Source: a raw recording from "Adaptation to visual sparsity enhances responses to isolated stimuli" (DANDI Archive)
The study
The authors image genetically targeted motion-vision neurons in the optic lobe of living, head-fixed Drosophila while light and dark patterns are shown, and ask how these neurons adapt to stimulus sparsity, i.e. whether contrast changes are rare and isolated or dense.

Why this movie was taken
It is one of many recordings across cell types, not chosen for what it shows, and may be uneventful. Mi1 neurons (ON-pathway medulla cells) express GCaMP6f (brighter = more calcium; metadata genotype +;UASGC6f;R19F01) in a female aged 2-7 days. One two-photon plane. Top: fluorescence, fixed contrast, gamma 0.8. Bottom: difference from each pixel's median over this clip (grey none, white brighter, black dimmer). The clip is about one minute (0-59.69 s, 195 frames, about 0.31 s each, 4 raw frames averaged), starting 13.9 min into a 15 min recording. Times assume 13 frames/s; the file also carries a conflicting rate of 3. Stimulus identity and timing, and scale, are not recorded. Background was subtracted and images smoothed; bleaching was not corrected. Speckle is photon noise; paired black and white edges may be tissue motion, faint stripes stray stimulus light. The view may be rotated or mirrored.

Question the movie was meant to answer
Does calcium in Mi1 neurons change during visual stimulation, when, where, and together or separately across the field?

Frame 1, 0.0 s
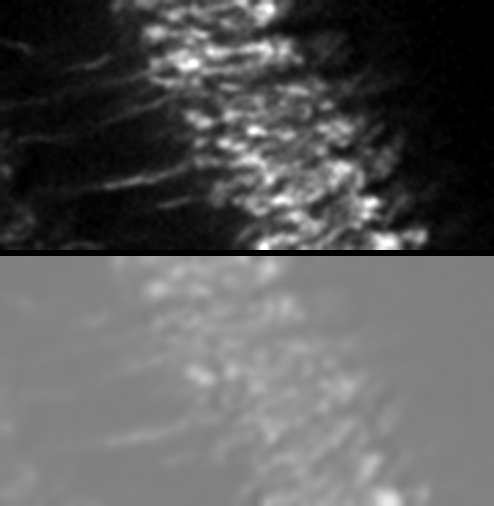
Mi1 neurons are columnar ON-pathway cells, roughly one per medulla column, so neighbouring cells sample neighbouring points in visual space. Each takes input from lamina neurons, notably L1, and drives T4 motion detectors in layer M10. In other work, activating L1 lowers Mi1 calcium [PMC6079023], so brightening, which hyperpolarises L1, should release Mi1 from inhibition. Losing GluClα throughout the brain abolishes ON responses, but losing it only in single cell types after L1 does not, and GABA receptors contribute too [PMC6845231], so the L1 synapse is only part of the mechanism. The experiment asks how these responses adapt when contrast changes are sparse or dense.

Here, the arbors of many Mi1 cells form an oblique band of bright varicosities, and single thin neurites leave one side, probably axon segments or fibres to cell bodies. Faint rounded profiles beyond those neurites may be somata, but I cannot assign the medulla layer.

The population starts with calcium about a third above its typical level for this clip: nearly the whole band and several neurites are brighter than their own medians, most strongly in a few varicosities, including one at the band's lower end. Shared elevation suggests a widespread recent ON input or high tonic activity, although later uncorrected bleaching or a slow focus shift could also make the first frame look bright. The lack of paired light and dark edges argues against sideways tissue movement.

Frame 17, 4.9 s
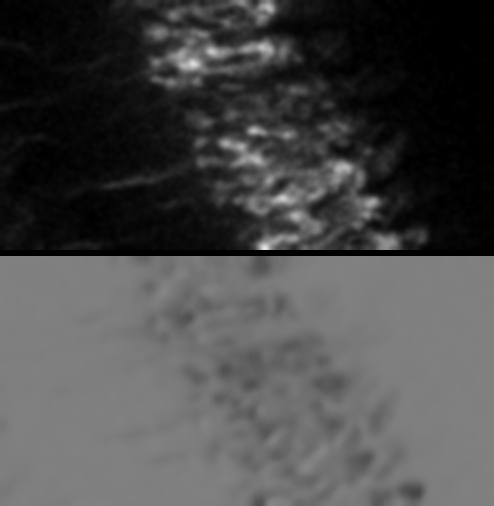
Mi1 fluorescence across the band swings up and down together rather than declining steadily: it eases by 1.2 s, recovers by 1.5 s to its highest level here (about 40% above median), falls to about its median at 3.4 s, rebounds by 4.0 s and is about 23% below median at 4.9 s. These swings take under a second, slow enough for GCaMP6f to follow. If they are calcium, many neighbouring columns are receiving shared drive, as wide-field flicker might produce: light periods relieve L1's inhibition of Mi1, and dark periods restore it. The last drop is uneven, deepest in the middle of the band and in a varicosity at its lower end.

The neurites and soma-like profiles rise and fall in step with the arbors, as calcium changing throughout the cells would do; a shared change in collected light or a small axial movement would look similar. At 4.9 s the neurites are fainter but keep their courses, and the varicosities keep their pattern, so a large focal shift is unlikely. The rebounds show that bleaching or slow focus drift alone cannot explain the high start. Without stimulus timing, I cannot tie these swings to light.

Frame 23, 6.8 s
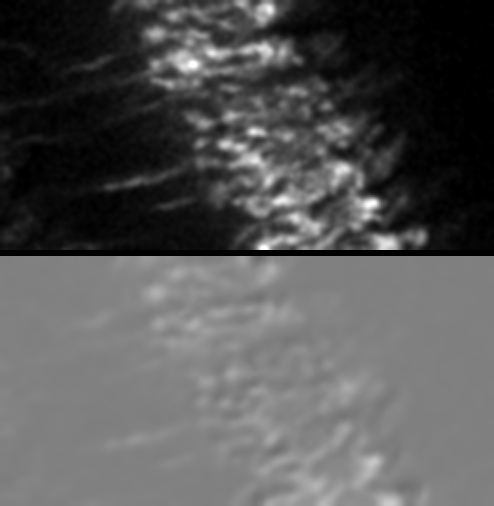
Mi1 calcium appears to recover, lapse and recover again, with columns rejoining at slightly different times. Fluorescence returns close to its median at 5.2-5.5 s, falls about 22% below it at 5.8 s in nearly the same pattern of deficits as at 4.9 s, then climbs over about 1 s to above median across the band. Arbors at the lower end lead this climb, already about 9% above median at 6.5 s while the upper and middle arbors are still just below; by 6.8 s the middle has passed its median by about 15%, with both ends about 25% above.

If this is calcium, shared drive is layered on regional differences, perhaps because column groups view different parts of the stimulus or differ in gain. Release from L1 inhibition could produce the rise, but the stimulus is unknown.

Varicosities largely keep their positions, which argues against large sideways movement. Several thin neurites brighten with the arbors, as calcium rising throughout the cells would do. A small repeated focal shift or shared change in collected light remains possible.

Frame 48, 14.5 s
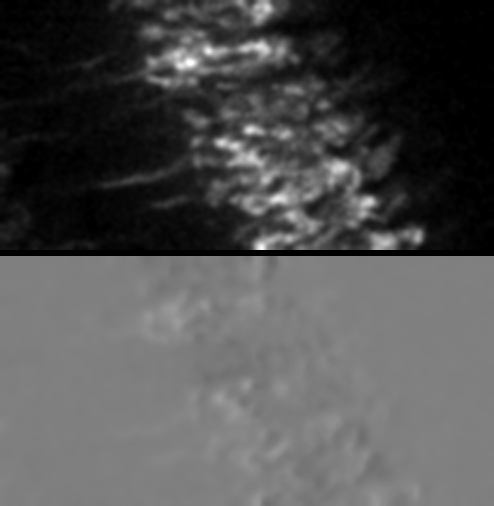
Different parts of the Mi1 population now diverge on top of shared swings. The whole band peaks about 30% above median at 8.3 s, then by 9.2 s the upper end and upper middle have dimmed to 15-20% below median while the lower arbors remain near or above theirs. At 10.5 s much of the band brightens within 0.3 s, but by very different amounts: the upper end jumps to 46% above median, the upper middle climbs only from well below to about its median, and the lower arbors gain about 10%. Most arbors dip again around 11.7 s, deepest in the upper middle, rebound to about 18% above median at 12.3-12.9 s, and dip once more at 13.8-14.2 s.

Because each Mi1 samples one point in visual space, this fits light and dark elements reaching column groups at different times or strengths, though the stimulus remains unknown. The 10.5 s rise follows the arbors and spares the background, favouring calcium over stray light.

By 14.5 s most arbors are near median, with modest elevation in two clusters. Varicosities have shifted slightly toward the thin neurites, so fine paired edges there probably reflect movement.

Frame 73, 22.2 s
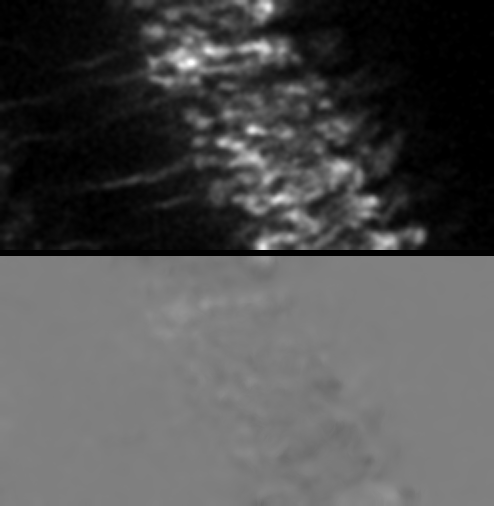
The Mi1 population keeps swinging rapidly, and most swings are shared. Arbors are above median almost everywhere at 15.4-16.3 s, dip to about 18% below at 17.2 s, jump to 25% above at 18.2 s, and are low again at 18.8-19.1 s and 19.7 s, when nearly the whole band is about 23% below median. They regain about 23% above median by 20.0 s, within 0.3 s, and dip again at 20.6 s. The upper end departs from the rest: it is still raised at 16.9 s, when the columns below have already dimmed, and stays high at 18.5 s after the others have fallen back. The upper middle falls furthest in each dip.

Repeated common reversals could reflect wide-field light and dark periods that relieve and restore L1 inhibition, and the upper end's extra activity fits local input; both are guesses without the stimulus. During the dips the varicosities keep their shapes and the main neurites remain traceable, dimming in step with the arbors, so calcium explains them better than a large focal shift.

By 22.2 s most arbors are near median, so these swings have left no lasting trend.

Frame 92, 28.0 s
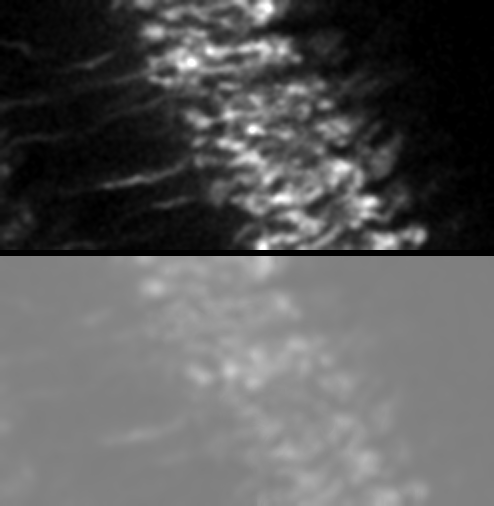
The Mi1 population moves into a more sustained, shared rise in calcium, with some columns gaining more than others. Nearly the whole band steps above median at 22.5 s and stays about 15-30% above through 26.5 s, apart from small fluctuations. It eases to only about 7% above at 26.8 s, then climbs to its strongest of this interval, about 34% above, at 28.0 s. An upper-middle cluster of varicosities exceeds its neighbours from the first step at 22.5 s onward and is 57% above its median at the end; before about 20 s these columns had been the weakest.

GCaMP6f decays within about a second, so several seconds of elevation probably need continued or repeated drive, such as maintained or recurring light that relieves L1 inhibition. A change in behavioural state is another possibility: in other work, octopamine alters ON-pathway neurons' responses. Neither can be tested here.

The fine paired edges at 27.1 s indicate slight tissue movement. By 28.0 s thin neurites and faint soma-like profiles are also brighter. The main varicosities and neurites keep their layout, favouring calcium, but a small focal shift may contribute.

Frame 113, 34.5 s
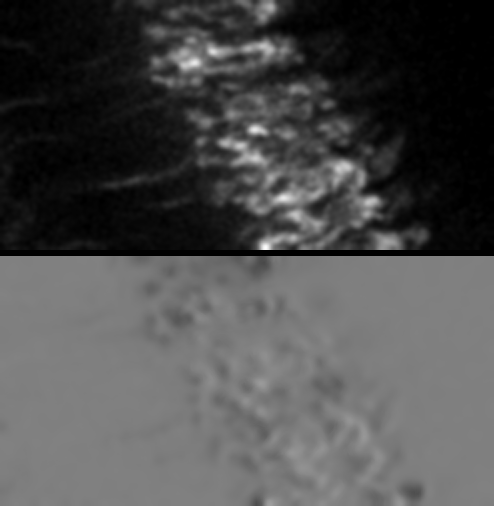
Mi1 calcium breaks into repeated shared pulses, with one group of columns staying stronger than the rest. Band fluorescence returns to its median at 29.8 s, rebounds to about 27% above at 31.1 s, and after brief lapses near 31.4 s and 32.3 s rises again at 32.9 s and 33.5 s, when it is about 39% above median, the highest here. The upper-middle cluster takes part in each swing, almost reaching its own median at 29.8 s, but otherwise exceeds its neighbours and is 72% above median at 33.5 s.

Each rise or fall takes a few hundred milliseconds, so the common drive is probably recurring rather than tapering. Fluctuating wide-field light that repeatedly relieves L1 inhibition could do this, although the stimulus is unknown. The cluster's excess scales with the shared pulses, which fits higher gain or stronger input in those columns and is hard to explain by uniform focal drift.

From 33.8 s the whole band falls, reaching about 9% below median at 34.5 s, most at the upper end. The tissue has shifted slightly away from the thin neurites, but the neurites fade only in step with the arbors, so movement probably contributes to this drop without being its main cause.

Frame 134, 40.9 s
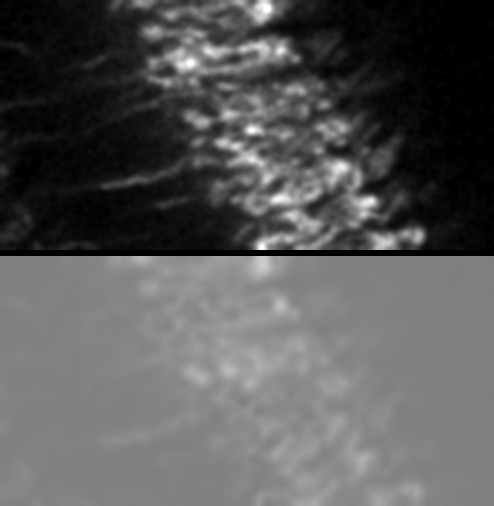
Mi1 calcium falls deeply across the whole band, recovers, and lapses twice more before rising again. Fluorescence drops to about 40% below median at 35.1 s, the deepest shared dip so far, with the upper end nearly 60% down, and is almost back by 36.0 s. After a smaller dip at 36.3 s, the upper-middle cluster leads a rise at 36.6 s that the upper end joins at 36.9 s. The band stays raised until about 38.2 s, falls to a third below median at 39.4 s, most at its two ends, and recovers to above median by 40.0 s. At 40.9 s it is 28% above, most strongly in upper-end varicosities and the same cluster. A patch on the side away from the thin neurites lags the recovery at 35.7-36.3 s.

Wide-field darkening that restores L1 inhibition, alternating with light that relieves it, could produce these swings, with higher gain in the cluster, but the stimulus is unknown.

The tissue is slightly displaced at 35.1 s and has largely returned by 36 s, so movement may exaggerate the first dip. At 39.4 s it is not displaced, varicosities hold their layout, and neurites dim in step with the arbors, favouring calcium.

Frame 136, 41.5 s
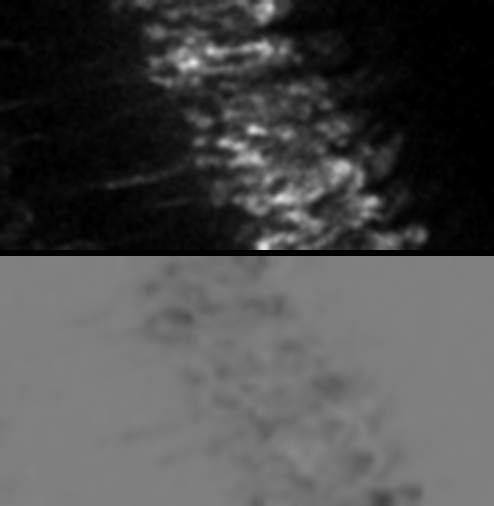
Mi1 calcium appears to fall across nearly the whole band within about 0.6 s, ending the rise seen at 40.0-40.9 s. Most arbors are back near median by 41.2 s, with only traces of elevation at the upper end, in the upper-middle cluster and in a lower-middle group. By 41.5 s the band averages about 17% below median, most deeply in some upper-end varicosities, a patch on the side away from the thin neurites and the lower end. Parts of the lower-middle group stay near or slightly above median.

GCaMP6f can decay this fast if drive stops abruptly, so wide-field darkening that restores L1's inhibition of Mi1 could explain the shared drop, with the spared columns perhaps still receiving light.

Varicosities have shifted slightly away from the thin neurites, and the neurites fade, but roughly in proportion to the arbors, as in the earlier dips. A small movement may therefore colour the pattern, but it is unlikely to account for most of a fall that keeps the varicosities' layout. A common loss of collected light cannot be excluded.

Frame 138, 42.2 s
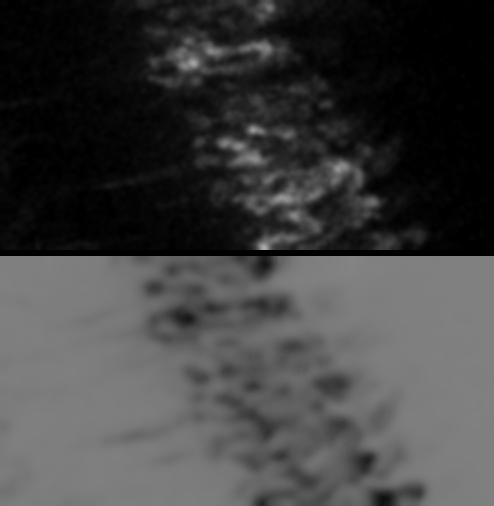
Mi1 fluorescence keeps falling in nearly every column, so the drop seen at 41.5 s was only the beginning of a larger shared decline. The deficit deepens steadily through 41.8 s to 42.2 s and largely keeps its pattern. It is greatest in upper-end varicosities and at the lower end, on the side away from the thin neurites. The lower-middle group has now lost its slight elevation, although parts of it still fall least. My idea that those columns were still receiving light is therefore weaker: they may simply have dropped later or less.

If this is calcium, continued wide-field darkening, with L1 inhibition restored, could let it drain from the arbors, and GCaMP6f decay would smooth the fall over several hundred milliseconds. The varicosities hold their places and shapes, so further sideways movement cannot explain the loss. However, the neurites and soma-like profiles fade too. An axial shift or a general loss of collected light remains a strong alternative.

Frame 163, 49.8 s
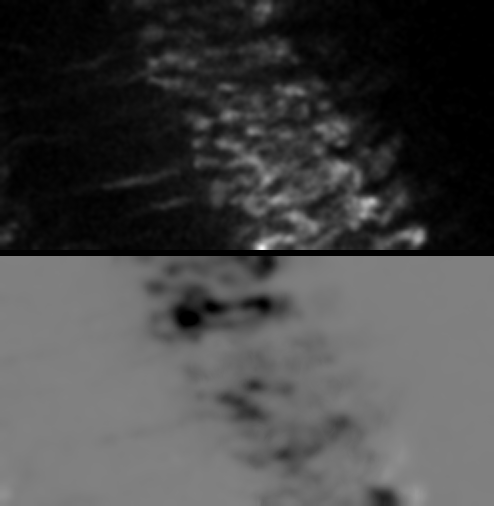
Mi1 calcium reaches a floor and recovers only in part, and the rapid shared swings stop. Band fluorescence bottoms out about 63% below median at 42.8 s. The upper middle recovers first and comes within about 5% of its median at 45 s; the middle follows, and the lower arbors lag, still about three-quarters down at 43.1 s. From 46 s the middle slips slowly back to about a third below median, while the lower end keeps gaining. The upper end stays about 60-70% down, so the population as a whole remains about 40% below median at 49.8 s. Between 46 and 50 s fluorescence drifts smoothly, without the sub-second reversals seen before 41 s.

The population has probably lost a fluctuating drive, as if dense visual input had ended or given way to darkness or rare events, with L1 inhibition mostly in place. The stimulus is unknown, so this is a guess.

The tissue slides toward the thin neurites between 42.5 and 43.4 s, by roughly half a varicosity's width, after most of the drop has happened, and drifts back to about its first position by 49.8 s. Upper arbors, middle arbors and neurites move together, which gives no sign of tilt. The upper-end loss deepens while the tissue returns, so low calcium probably explains much of it, although a change in depth cannot be excluded.

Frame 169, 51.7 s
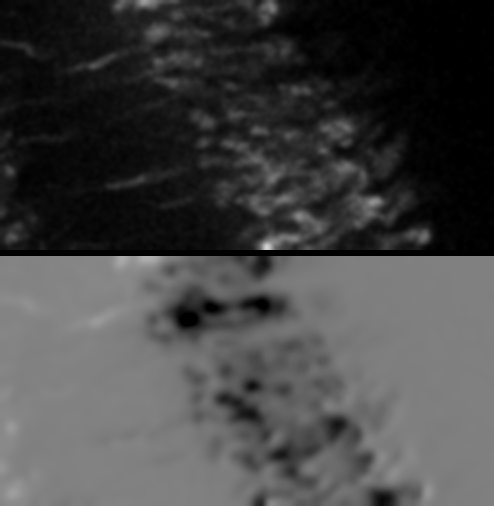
The Mi1 population holds steady until about 50.8 s, then most arbors dim slightly at 51.1 s and clearly by 51.4 s, after which other parts of the labelled cells brighten. The middle and lower arbors lose fluorescence together without losing their layout, ending about half below median, so a shared calcium fall, perhaps from darkening that restores L1 inhibition, could explain the decline.

At 51.7 s, within about 0.3 s, thin neurites near the upper end, varicosities at the band's upper edge and the soma-like profiles brighten abruptly, while the middle and lower arbors stay dim and one lower neurite fades. The tissue also jumps away from its displaced side, the arbors moving away from the neurites all along the band by the same amount. The uppermost neurite brightens far more than this sideways jump can explain, because it remains much brighter when followed to its new place. Calcium entering the uppermost cells could do this, and so could a change in depth that brings these fibres into focus; probably both the movement and a regional rise are real.

Most other upper-end arbors keep their deficit, so any new drive is still confined to the upper edge.

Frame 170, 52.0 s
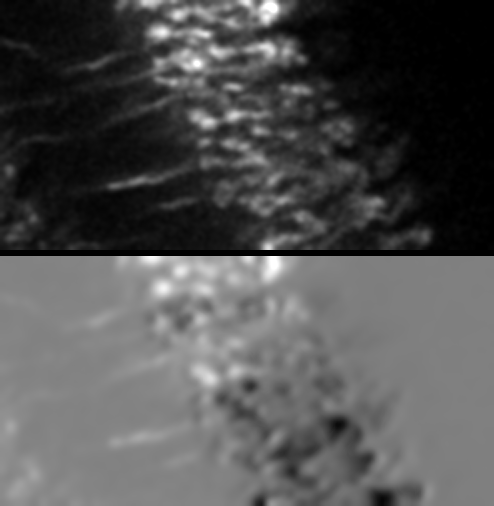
Mi1 cells at the upper end and upper middle of the band brighten sharply within about 0.3 s, the top of the band going from about 45% below its median to over 80% above, while the lowest arbors stay as dim as before. This is probably a regional calcium rise. Many upper varicosities seen faintly at 51.7 s intensify in nearly the same places, and the lower arbors hold their layout, so uniform focal movement cannot explain it. GCaMP6f can rise this fast, and local brightening that releases these columns from L1's inhibition is one possible cause.

The gain weakens down the band and, in the middle, favours the side facing the neurites. Several neurites brighten too, including a lower one that had just faded, consistent with calcium entering them or with a better-placed focal plane. The tissue has moved only slightly more since 51.7 s, and by about the same amount along the band, which gives little support to tilt.

The upper varicosities are thus still in the imaged plane and able to shine, so their long deficit was probably mostly low calcium. Patches near the upper loop remain below median.

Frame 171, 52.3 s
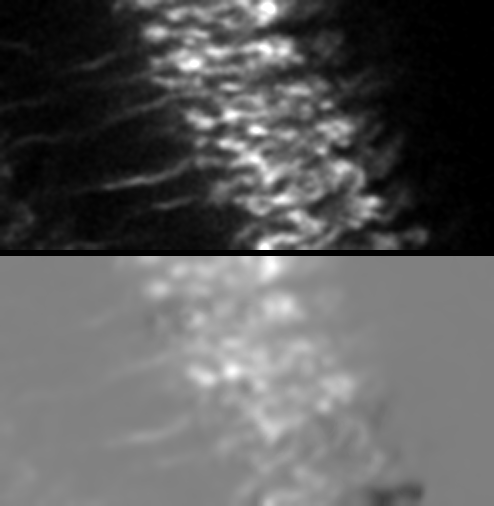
Mi1 fluorescence now rises in the middle and lower arbors, about 0.3 s after the upper end, so the regional brightening becomes nearly band-wide. Many middle varicosities that were below median at 52.0 s brighten in almost the same places and pass it, by about 50% in the middle and nearly 90% in the upper middle. The lower arbors gain less, and a patch at the lower end, away from the neurites, stays low. At the upper end, the topmost varicosities hold level while those of the upper loop still climb.

Because neighbouring columns view neighbouring points, a bright edge crossing the visual field could release them from L1 inhibition in this order. With two time points and no stimulus record, that is a guess; differing response latencies would look similar.

Movement occurs too. The arbors shift slightly toward the neurites, partly reversing the 51.7 s displacement, and faint processes appear beyond the band's outer side. The neurites and soma-like profiles are already dimming while the arbors brighten. Calcium falling first in the fibres or a small change of depth could explain that, but a uniform gain in collected light could not.

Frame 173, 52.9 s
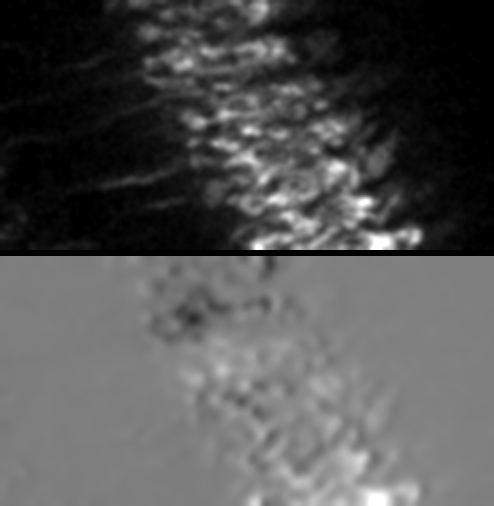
Mi1 activity now seems to finish passing down the band, with the lower arbors rising as the upper ones fall. By 52.6 s the lower arbors are nearly 60% above their median, and the lower-end patch that was low at 52.3 s becomes one of the brightest, brightening in nearly the same shape. By 52.9 s upper-end varicosities are mostly at or below median, most clearly in one cluster, and the middle has eased, while the lower end remains raised.

The half-rise travels smoothly from 51.8 s at the upper end to 52.4 s at the lower end, as a bright edge crossing the visual field would produce. In two other Mi1 recordings from this study, similar waves recur about every 6 s, take up to about 0.6 s, and alternate in direction along the band, which fixed latency differences would not do. A visual edge is therefore the likeliest cause here too, although only one wave is seen and its stimulus is unrecorded.

The arbors shift further toward the neurites, mainly by 52.6 s, but the upper, middle and lower regions shift equally, which argues against tilt. Nearly every region also peaks above its highest earlier level, which refocusing of the tissue would not readily explain.

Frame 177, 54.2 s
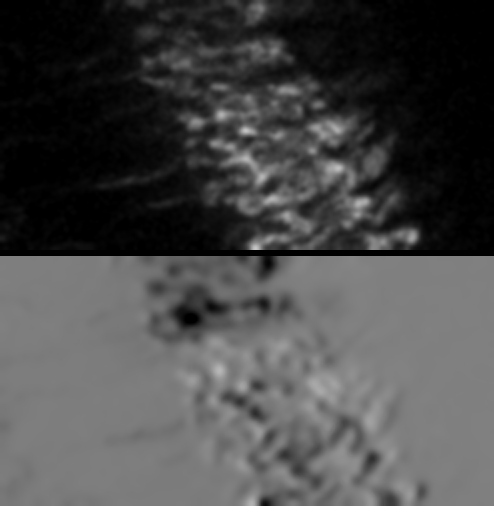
Mi1 calcium now decays behind the apparent wave: the lower end, last to rise, falls back past its median within about 0.6 s and is about 20% below it by 54.2 s, while the upper end keeps dimming. Upper-middle columns fade least and stay slightly raised. These smooth declines suit GCaMP6f decay after a brief ON drive ends, with L1 inhibition perhaps restored, though the stimulus is still unknown.

The lower-end varicosities dim almost in place and keep their shapes. The tissue drifts a little further toward the neurites, all parts of the band moving together, so it has not reversed in a way that would undo the lower-end rise; the fall is therefore probably a real loss of calcium.

The upper end is again well below median, by more than half, most deeply in the cluster already low at 52.9 s. The same varicosities shone brightly two seconds earlier, so low calcium probably accounts for most of this. Most neurites fade too, while a rounded profile on the outer side stays clear, so a small focal change remains possible.

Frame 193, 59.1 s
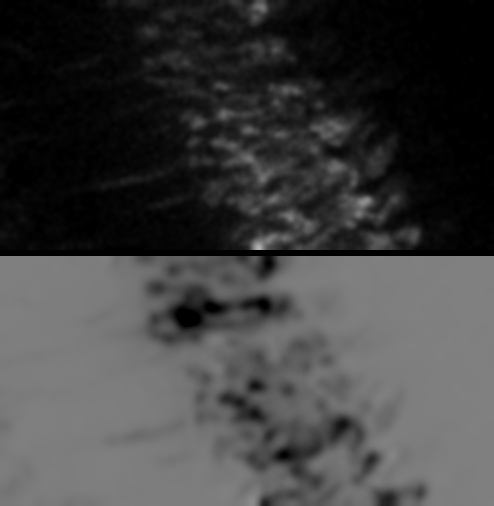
Mi1 calcium probably drains slowly across the band, with no new wave or rebound. The upper-middle columns, slightly raised at 54.2 s, reach their median by about 54.5 s, are a quarter below it at 55.7 s and about 40% below at 56.6 s. The decline then nearly pauses from 56.9 to 58.2 s, with the band about half below its median, and resumes to the dimmest state of this interval at 59.1 s. The upper end deepens its deficit by 55.4 s and then changes little, while a few lower-end varicosities stay comparatively bright.

This takes several seconds, longer than GCaMP6f decay after one brief event, so tonic drive may be tapering, or calcium may be clearing slowly after the 52-53 s activity. Sustained darkness with L1 inhibition is another possibility.

Movement explains this decline poorly: individual varicosities dim in place, and the main neurites remain traceable with little loss. Bleaching could add a little, but earlier rebounds argue against it as the main cause. The tissue stays slightly displaced toward the neurites throughout, which mixes paired edges into the pattern but does not change while the arbors dim.

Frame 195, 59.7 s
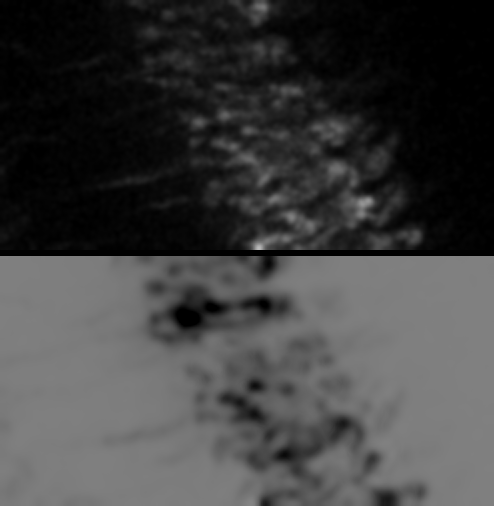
The Mi1 population stays in its low-calcium state to the end of the clip, with no new wave or rebound. From 59.1 to 59.7 s the pattern of deficits across the band barely changes. Some middle arbors look marginally dimmer, but by no more than the usual flicker, so the slow decline has levelled off or become too small to detect. The lower-end varicosities remain the brightest, and the main neurites stay traceable.

A plateau lasting only about 0.6 s fits calcium settling near a low baseline, probably with little ON drive and L1 inhibition in place, though a pause like the one before 58.2 s would look the same. The varicosities hold their positions, so the tissue is steady, though still slightly displaced toward the neurites. The upper end is still more than 70% below its median; its varicosities shone in this plane at 52 s, so low calcium is the likelier reason, with some change of depth not excluded. Without stimulus timing this quiet state cannot be tied to darkness or to adaptation.

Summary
Mi1 neurons form a columnar map of visual space and drive T4 motion detectors. In other work, L1 inhibits Mi1 [PMC6079023]; brightening relieves this and lets calcium rise, with GluClα and GABA receptors both contributing across parallel pathways [PMC6845231]. Here, Mi1 fluorescence swung rapidly for about 41 s, reversing one to two times a second, mostly in the whole band together but with regional differences. It was more often raised from 22.5 to 34 s, peaked at 33.5 s, and dipped deeply at 35.1 and 39.4 s. After 40.9 s it fell by more than half to a floor at 42.8 s and the rapid swings stopped. Middle and lower arbors recovered in part; the upper end did not. At 51.8-52.4 s one strong increase passed from the upper to the lower end, then decayed, and the band drifted to its dimmest state after 52 s at 59.7 s. Small movements affect some sizes, and no change can be tied to a stimulus.

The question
The movie answers this partly. Mi1 calcium very likely changes: varicosities brighten and dim in place within a second, and repeated rebounds rule out bleaching as the main cause. Changes are mostly shared (dips at 4.9, 35.1 and 39.4 s, the fall after 40.9 s) but also regional: at 10.5 s the upper end rises far more than the rest, an upper-middle cluster gains relative to its neighbours, and regions join in sequence around 52 s. Neurites and soma-like profiles follow the shared swings, as calcium throughout the cells would, though a common change in collected light is not excluded. Whether any change occurs because of visual stimulation cannot be answered without stimulus timing, nor can adaptation.

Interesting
1. Activity travelled down the band in about 0.6 s (half-rise 51.8-52.4 s). The likeliest cause is a bright edge crossing the retinotopic map: in two other Mi1 recordings from this study, similar waves recur about every 6 s and alternate in direction, which fixed latency differences would not produce. The tissue moved at the same time, but equally along the band, which argues against tilt. Confidence is moderate to high that the wave is calcium, moderate that it is visual. Edges in opposite directions with recorded timing should reverse its order.

2. The rapid swings ended after 40.9 s and a quiet state with a single isolated wave followed. Dense stimulation may have given way to sparse stimulation or darkness, or the fly's state may have changed, perhaps through octopamine. Confidence is high for the change, low for its cause. Aligning the stimulus record and tracking behaviour would separate these.

3. One upper-middle cluster was weaker than its neighbours during most dips between about 9 and 20 s, then stronger from 22.5 to 34 s and in most rises until 40.9 s, growing with the shared pulses rather than staying constantly raised. It may have had local light or higher gain. Confidence is moderate that it differed, low about why. Repeated full-field flashes, recordings in darkness and a calcium-insensitive marker to exclude focal drift would test this.

